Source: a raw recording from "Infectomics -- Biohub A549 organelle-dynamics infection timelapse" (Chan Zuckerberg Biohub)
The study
An archive of live A549 human lung adenocarcinoma cells carrying fluorescent organelle reporters, filmed over time on Mantis, a combined label-free and light-sheet microscope, without virus or after Zika or dengue virus. With this marker the record lists nine uninfected fields (well B1) and nine dengue fields (well B2).

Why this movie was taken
It is one field of the dengue well (MOI 5), filmed as part of a systematic collection and not chosen for any event; it may be uneventful. Top panel: fluorescence, green = H2B (nucleus), magenta = CAAX (plasma membrane). Bottom panel: label-free phase of the same field, one plane. No channel shows which cells are infected. 44 frames, 28.1 min apart, from 4 h to 24.13 h after infection (taking the archive's hours post perturbation as the first frame); 0.182 µm per pixel. The fluorescence is a projection that may not span the cells' whole depth, shown with gamma 0.7 and fixed contrast; the brightest parts can saturate. Bleaching, drift and focus are not corrected. Fields of one well can overlap, so they are not independent replicates.

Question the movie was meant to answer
How do the nuclei, plasma membrane and overall form of cells in a dengue-exposed well behave over this period, and does this differ from uninfected cells?

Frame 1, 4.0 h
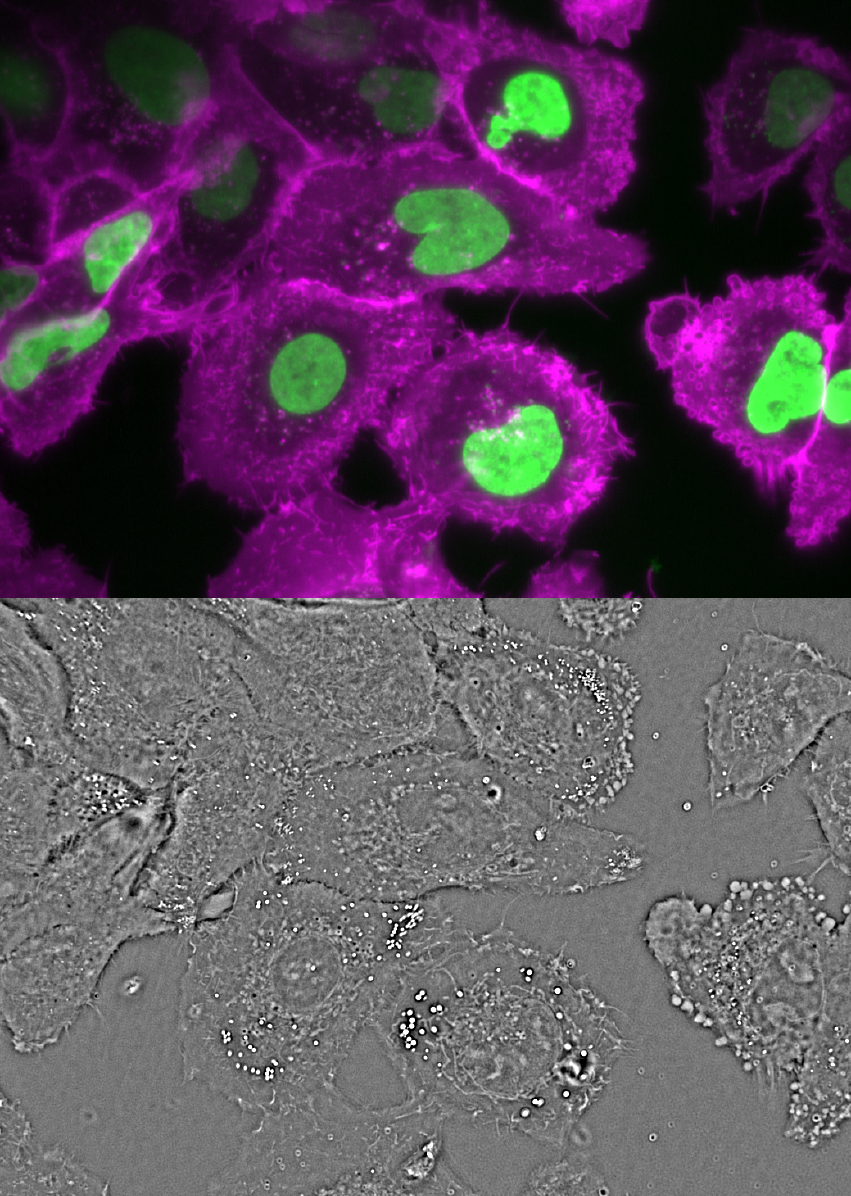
These are A549 cells, a lung adenocarcinoma line that grows as flat, motile, loosely joined epithelial cells. H2B is built into nucleosomes and reports chromatin and nuclear shape. The CAAX tag is lipid-modified and anchors in the inner leaflet of the plasma membrane, with some on internal membranes. Dengue virus enters by endocytosis, fuses in acidified endosomes and replicates on remodelled ER, so infection itself is invisible here. The movie can only ask whether nuclei and cell surfaces change downstream of it.

At 4 h, when entry and first translation are probably under way, most cells look attached, spread and in interphase: their chromatin is uncondensed and none is in mitosis. Neighbours meet along membrane contacts, while free edges carry filopodia and ruffles. One cell holds CAAX puncta in its nuclear indentation, probably endosomal or Golgi membranes. Refractile granules in several cells may be lipid droplets.

Nuclei are already irregular, some notched and one with a lobe or micronucleus-like bud, which is common in this aneuploid line. One cell, its nucleus pressed near a neighbour's across their shared membrane, is ringed by small blebs and one large one. Recent division, stress or early injury could each explain this, and one frame cannot assign it to virus.

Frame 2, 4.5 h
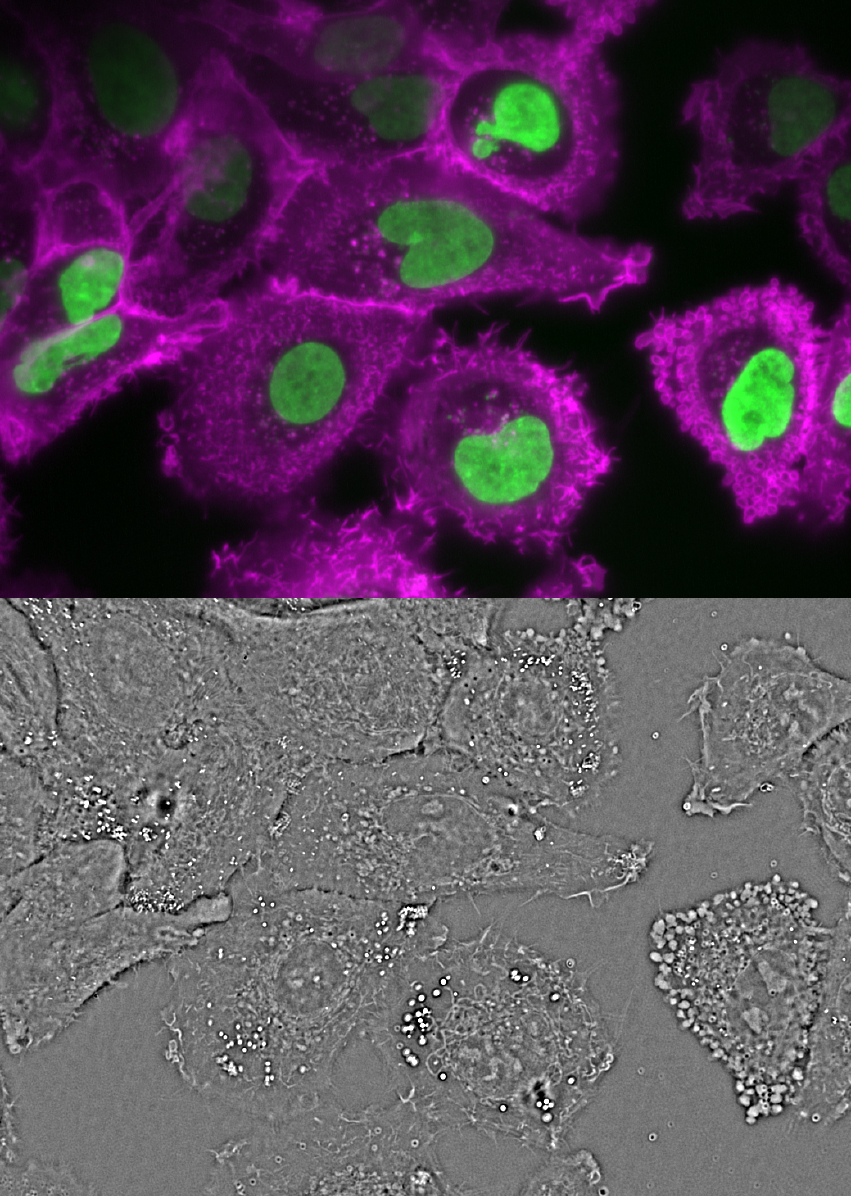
The blebbing cell is keeping its cortex in a highly contractile state. Its single large bleb is gone, probably retracted, and small membrane-bounded blebs now crowd its free margin and much of its surface, in both CAAX and phase. Blebs form where actomyosin pressure lifts membrane off a weakly attached cortex. Individual blebs usually last about a minute, so these are probably new ones. Its nucleus has moved back from the shared border but stays whole, with uncondensed chromatin and visible nucleoli, so apoptotic execution is not evident. Stress and re-spreading after division remain possible, and nothing ties this to virus.

Other cells are remodelling their edges as motile A549 cells do. The elongated cell narrows its broad protrusion to a tapered arm with a ruffled tip, and the cell above the blebbing one raises a ruffled margin, both probably actin-driven. The notched and budded nuclei keep their form, so these irregularities are stable features rather than transient deformations.

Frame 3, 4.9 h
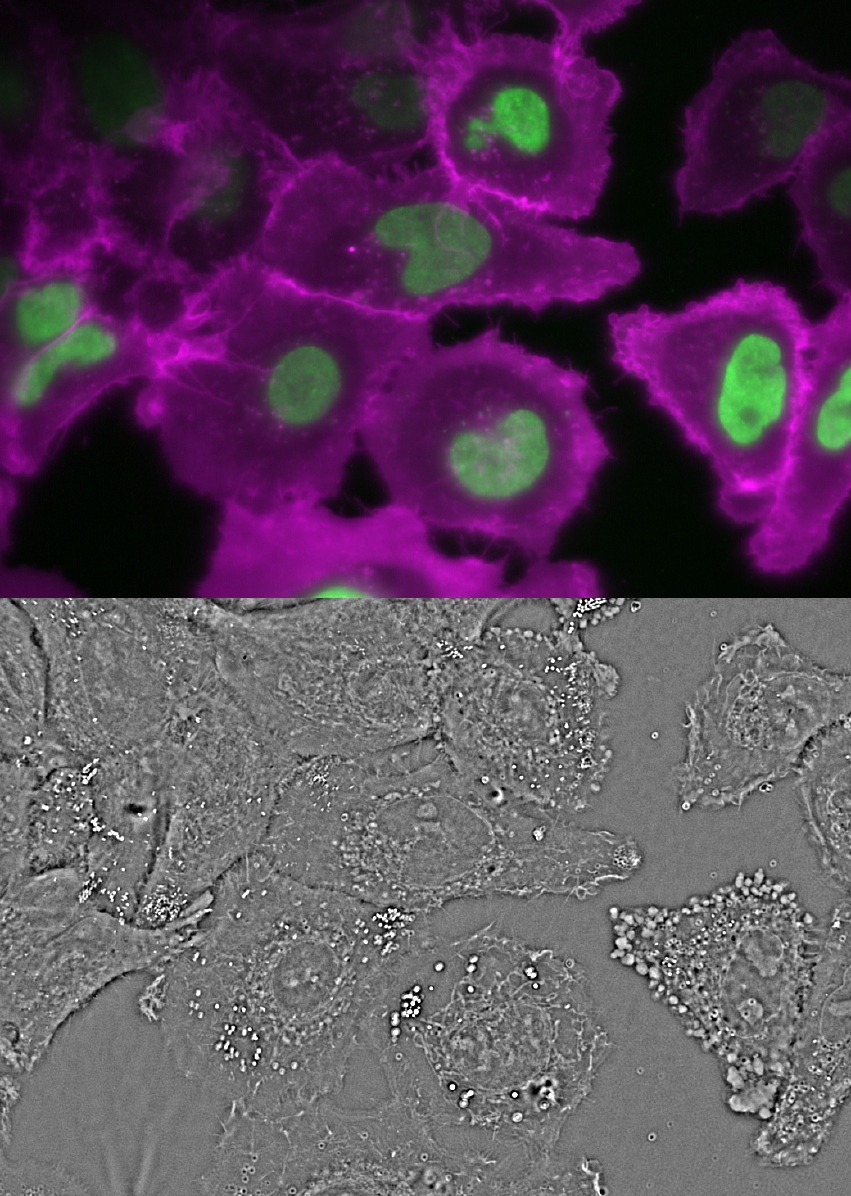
The blebbing cell stays contractile but is also changing shape. Its free corner is drawn out into the gap, while its opposite end now carries larger lobes beyond a CAAX-rich band, perhaps folded membrane at a bleb neck. Phase still shows small blebs crowding its margin, so their partial loss in CAAX probably reflects a different sampled depth, not recovery. Blebbing has therefore been seen in three successive frames, yet the nucleus remains whole, with nucleoli and uncondensed chromatin. That favours sustained cortical tension over apoptotic execution, with the cause still open.

Its neighbour pushes a broad, blunt process along their shared side into free space, probably by actin-driven spreading. The elongated cell's ruffled, branched tip has become a rounded lobe, showing how quickly these edges reorganise. A curved CAAX line now crosses its notched nucleus, possibly a surface fold or an overlapping neighbour. The apparent thinning of filopodia on the round cell may also be a depth effect. None of these changes identifies infection.

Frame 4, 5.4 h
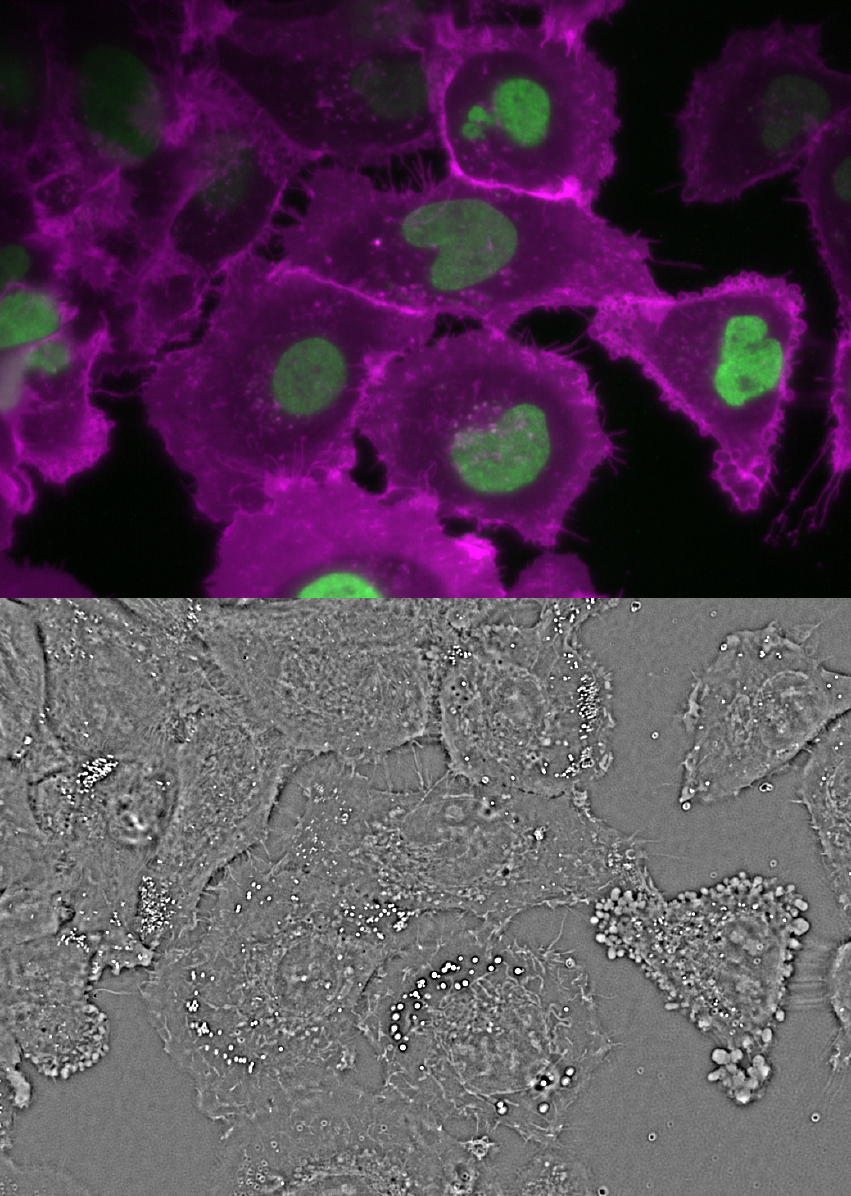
The blebbing cell has drawn apart from its neighbour and is still contracting. That neighbour withdrew the process it had just extended, leaving branched, beaded CAAX threads: retraction fibres, where membrane stayed adhered as the cell body pulled away. Phase also shows a row of straight threads still spanning the new gap, so their contact is reduced rather than lost. Blebs now also line the freed side, and their ring-like CAAX outlines support the earlier view that their partial loss was a depth effect. Its nucleus has become more deeply notched, probably squeezed by cortical or cytoskeletal forces, but the chromatin is not condensed or fragmented, so apoptotic execution is still not evident.

The elongated cell has spread its tapered arm into a broad, filopodia-bearing front that meets the blebbing cell's corner. Along its opposite edge, fine threads span new gaps to its neighbours, suggesting contacts are being pulled apart. The curved line over its nucleus has largely gone, favouring a transient fold or overlap.

At the left, another cell has pulled back and blebs along its free margin. Blebbing is therefore not unique to one cell, but neither case identifies infection.

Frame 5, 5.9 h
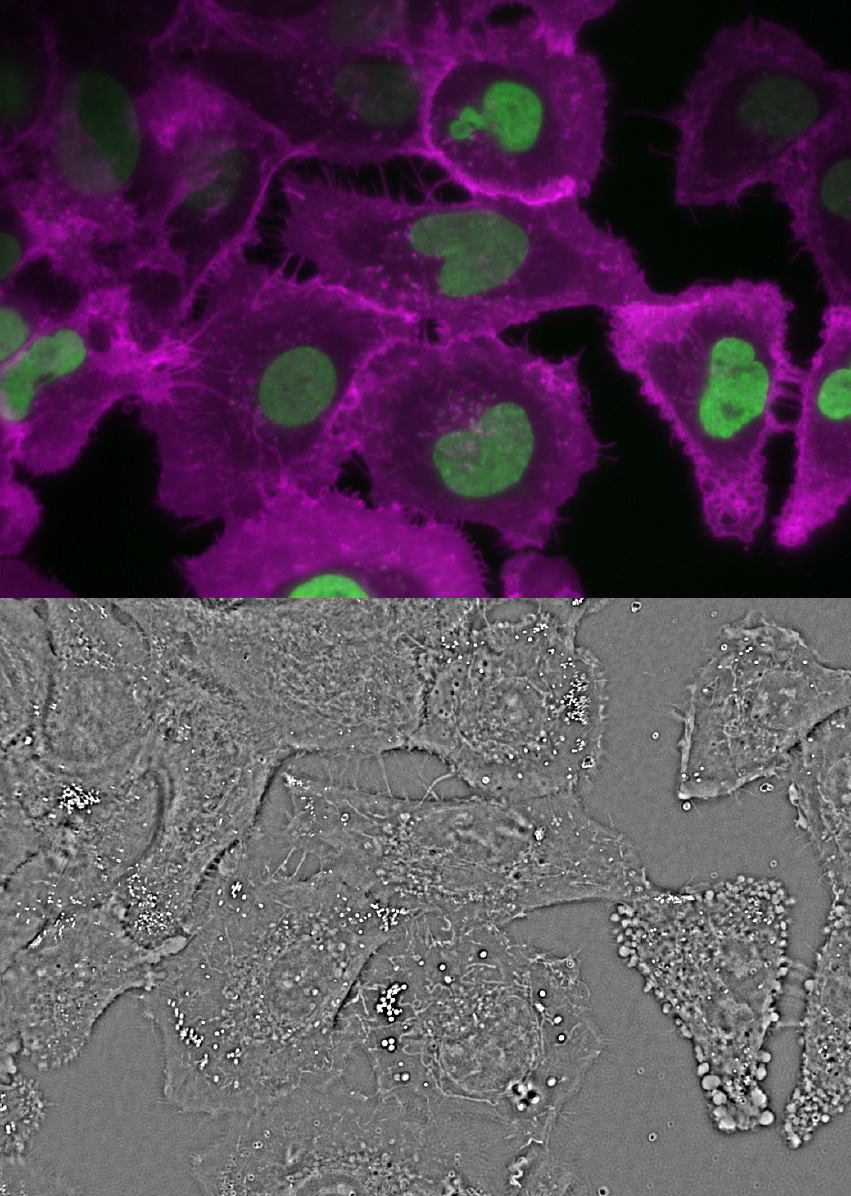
The blebbing cell is closing up with its neighbour again, and blebbing is now clearest in both. The neighbour has re-extended into the space where its retraction fibres lay, perhaps using them as adhesive tracks, and CAAX threads bridge the remaining gap. Its retraction was therefore undone within an hour. The first cell has lengthened beside it, its blunt end filled with ring-like bleb outlines. Its nucleus stays lobed and aligned with the cell's long axis, with a shallower notch and uncondensed chromatin. A cell that can elongate while blebbing argues further against apoptotic execution.

At the left, the cell that had pulled back has spread again: its margin carries few blebs and an arm reaches its neighbour, so blebbing can be reversible here. The elongated cell keeps separating from the cells above, with threads spanning a wider gap. In the round cell, an arc of refractile granules has regrouped into a cluster, probably by cytoskeletal transport. Infection remains unassigned.

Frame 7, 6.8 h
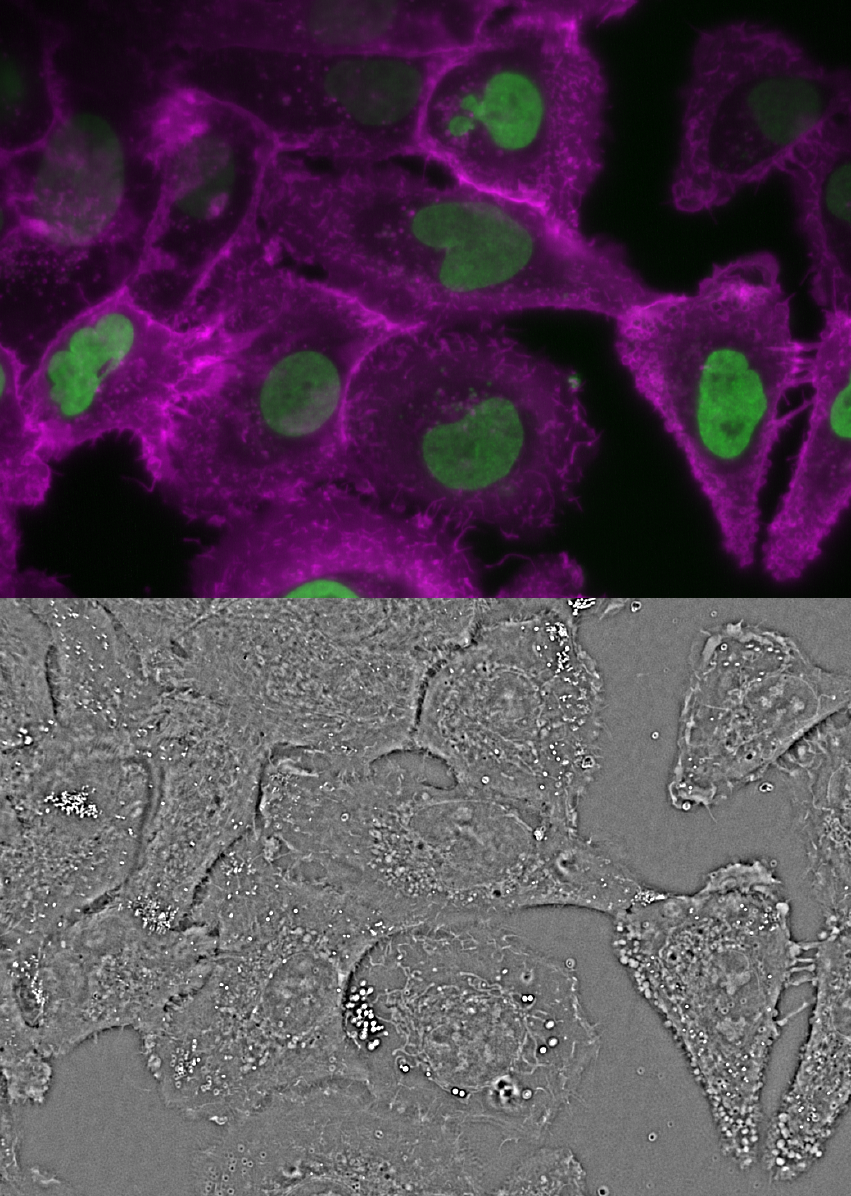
The blebbing cell adds actin-driven protrusion to its blebbing. At 6.3 h its lengthening end touches its neighbour's tip; by 6.8 h the two tips have parted, and the large blebs there have given way to small ones as the end narrows to a point. Along its sides the blebs are smaller and sparser in phase, and at the opposite edge it raises a broad ruffle. In other cells, lower cortical contractility or stronger membrane-cortex attachment favours protrusion over blebbing, and either could act locally here. Its nucleus is now a more compact oval with a shallow notch, consistent with reduced squeezing and against apoptosis. Its neighbour stays tethered by several thick membrane bridges and still blebs at its tip.

The elongated cell has reversed its separation from the cells above: a ruffle enters the gap by 6.3 h, and by 6.8 h the gap is nearly closed, so the opening was temporary.

At the left, the cell with the lobed nucleus moves inward, nucleus included, and its front interdigitates with its neighbour. This is ordinary motility and repair of contacts, with no sign of which cells are infected.

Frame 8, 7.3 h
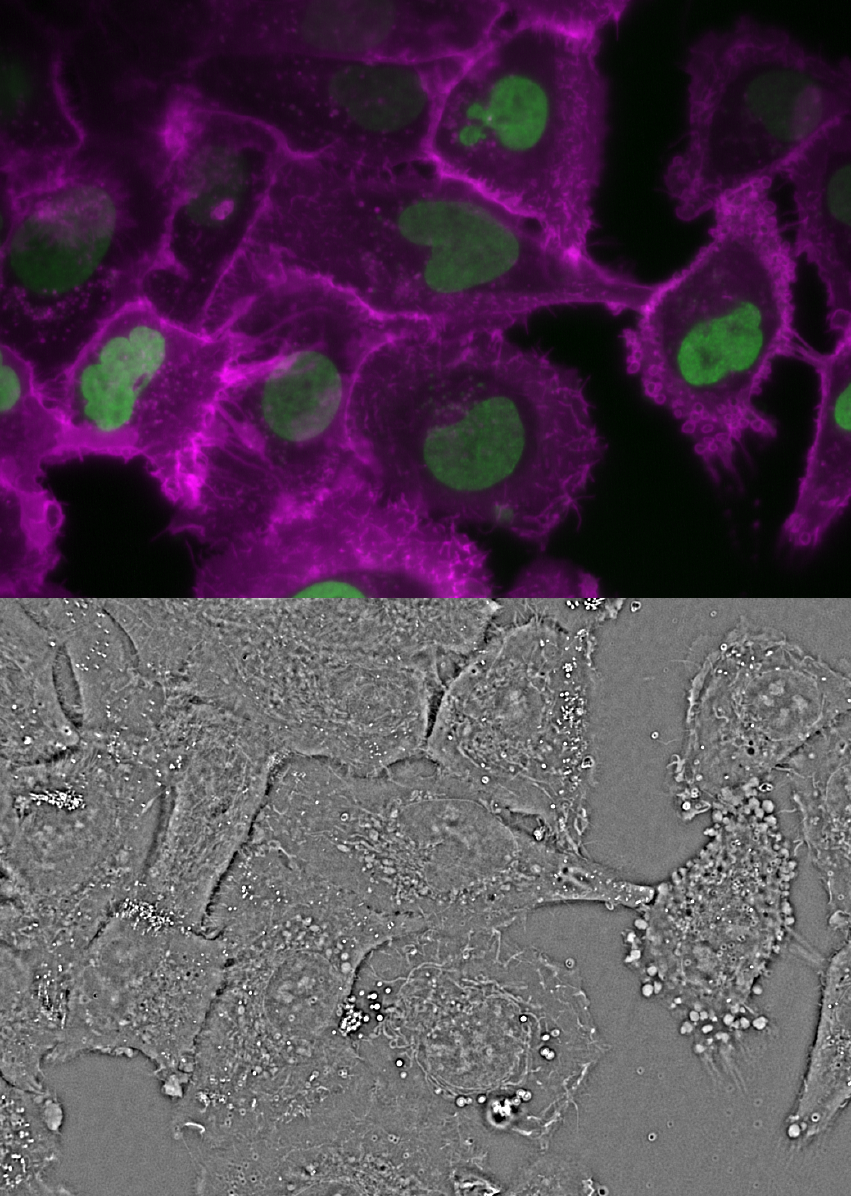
The blebbing cell has moved toward the side where it had raised its ruffle, pulling in its rear. The long tapered end seen at 6.8 h is gone, leaving fine CAAX retraction fibres where membrane stayed adhered, while the opposite end now reaches the cell above. Its nucleus moves the same way and turns oblique, so the whole cell body has shifted. Front adhesion with actomyosin contraction at the rear probably drove this.

Blebs have returned larger, especially along the retracting side, with ring-like CAAX outlines and bright beads in phase, so larger blebs and ruffles alternate in this cell. Detaching the rear probably frees membrane and raises cortical pressure. The nucleus is notched but whole and uncondensed, so apoptotic execution is still not evident.

Its neighbour narrows, and their bridges gather into one bundle of threads across a wider gap. The elongated cell's arm stays attached but thins, probably under tension. Infection remains unassigned.

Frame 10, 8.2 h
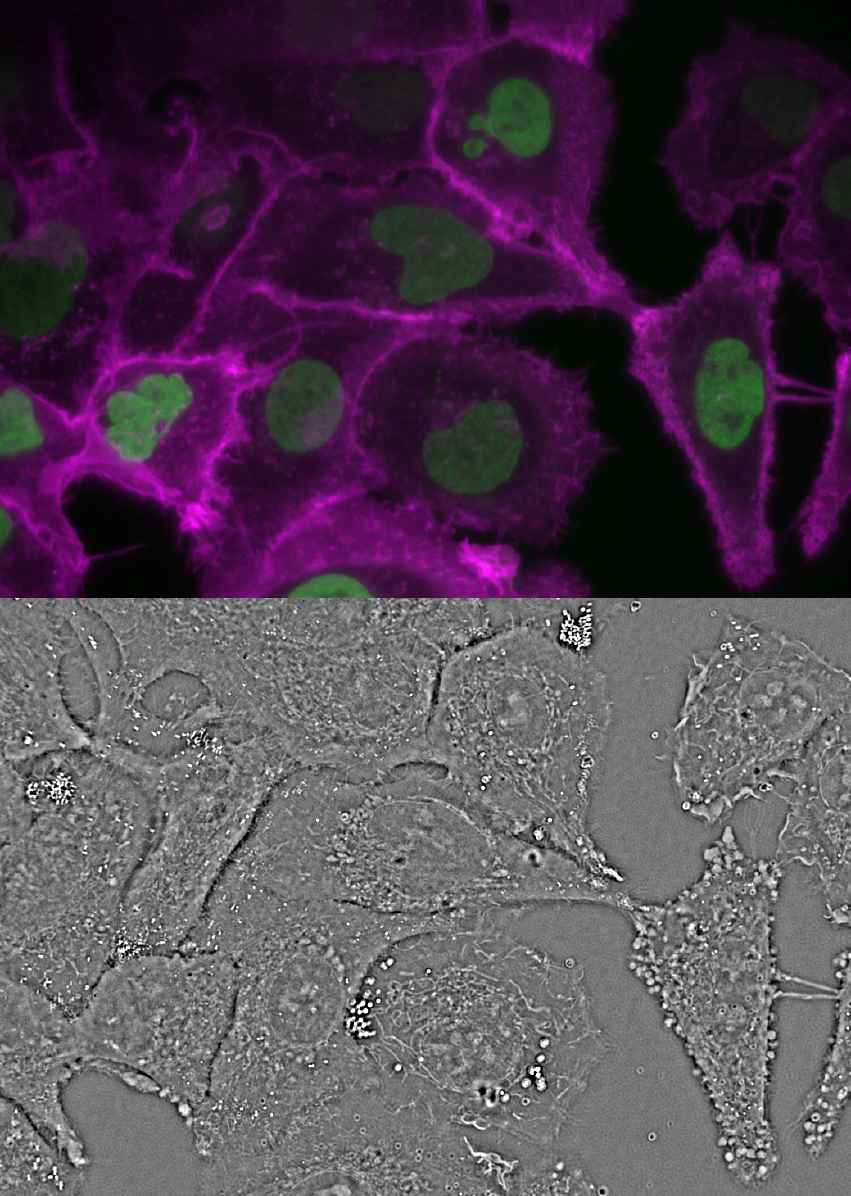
The blebbing cell has reversed its move, so the shift seen at 7.3 h was not persistent migration. By 7.7 h it has let go of the cell above, leaving thin membrane threads, and its tapered end has pushed back into the space where the retraction fibres lay. The nucleus returns with it and realigns along the cell's long axis.

That tip first extends as a cluster of large, ring-like CAAX blebs. By 8.2 h these have given way to smaller, tighter ones, while the opposite end sprouts a new point. Pressure-driven blebs probably advance the tip before a cortex reassembles beneath them, though the frames are too far apart to show this directly. The nucleus is elongated, whole and uncondensed.

Straight bridges still tie it to its neighbour. The cell with the budded nucleus now lays its edge along the elongated cell's thinning arm, and the elongated cell's nucleus shifts about 5 µm rearward. In the budded cell, one H2B lobe stays joined to the nucleus while the other is now a separate-looking round body about 4 µm across, probably a micronucleus. Infection remains unassigned.

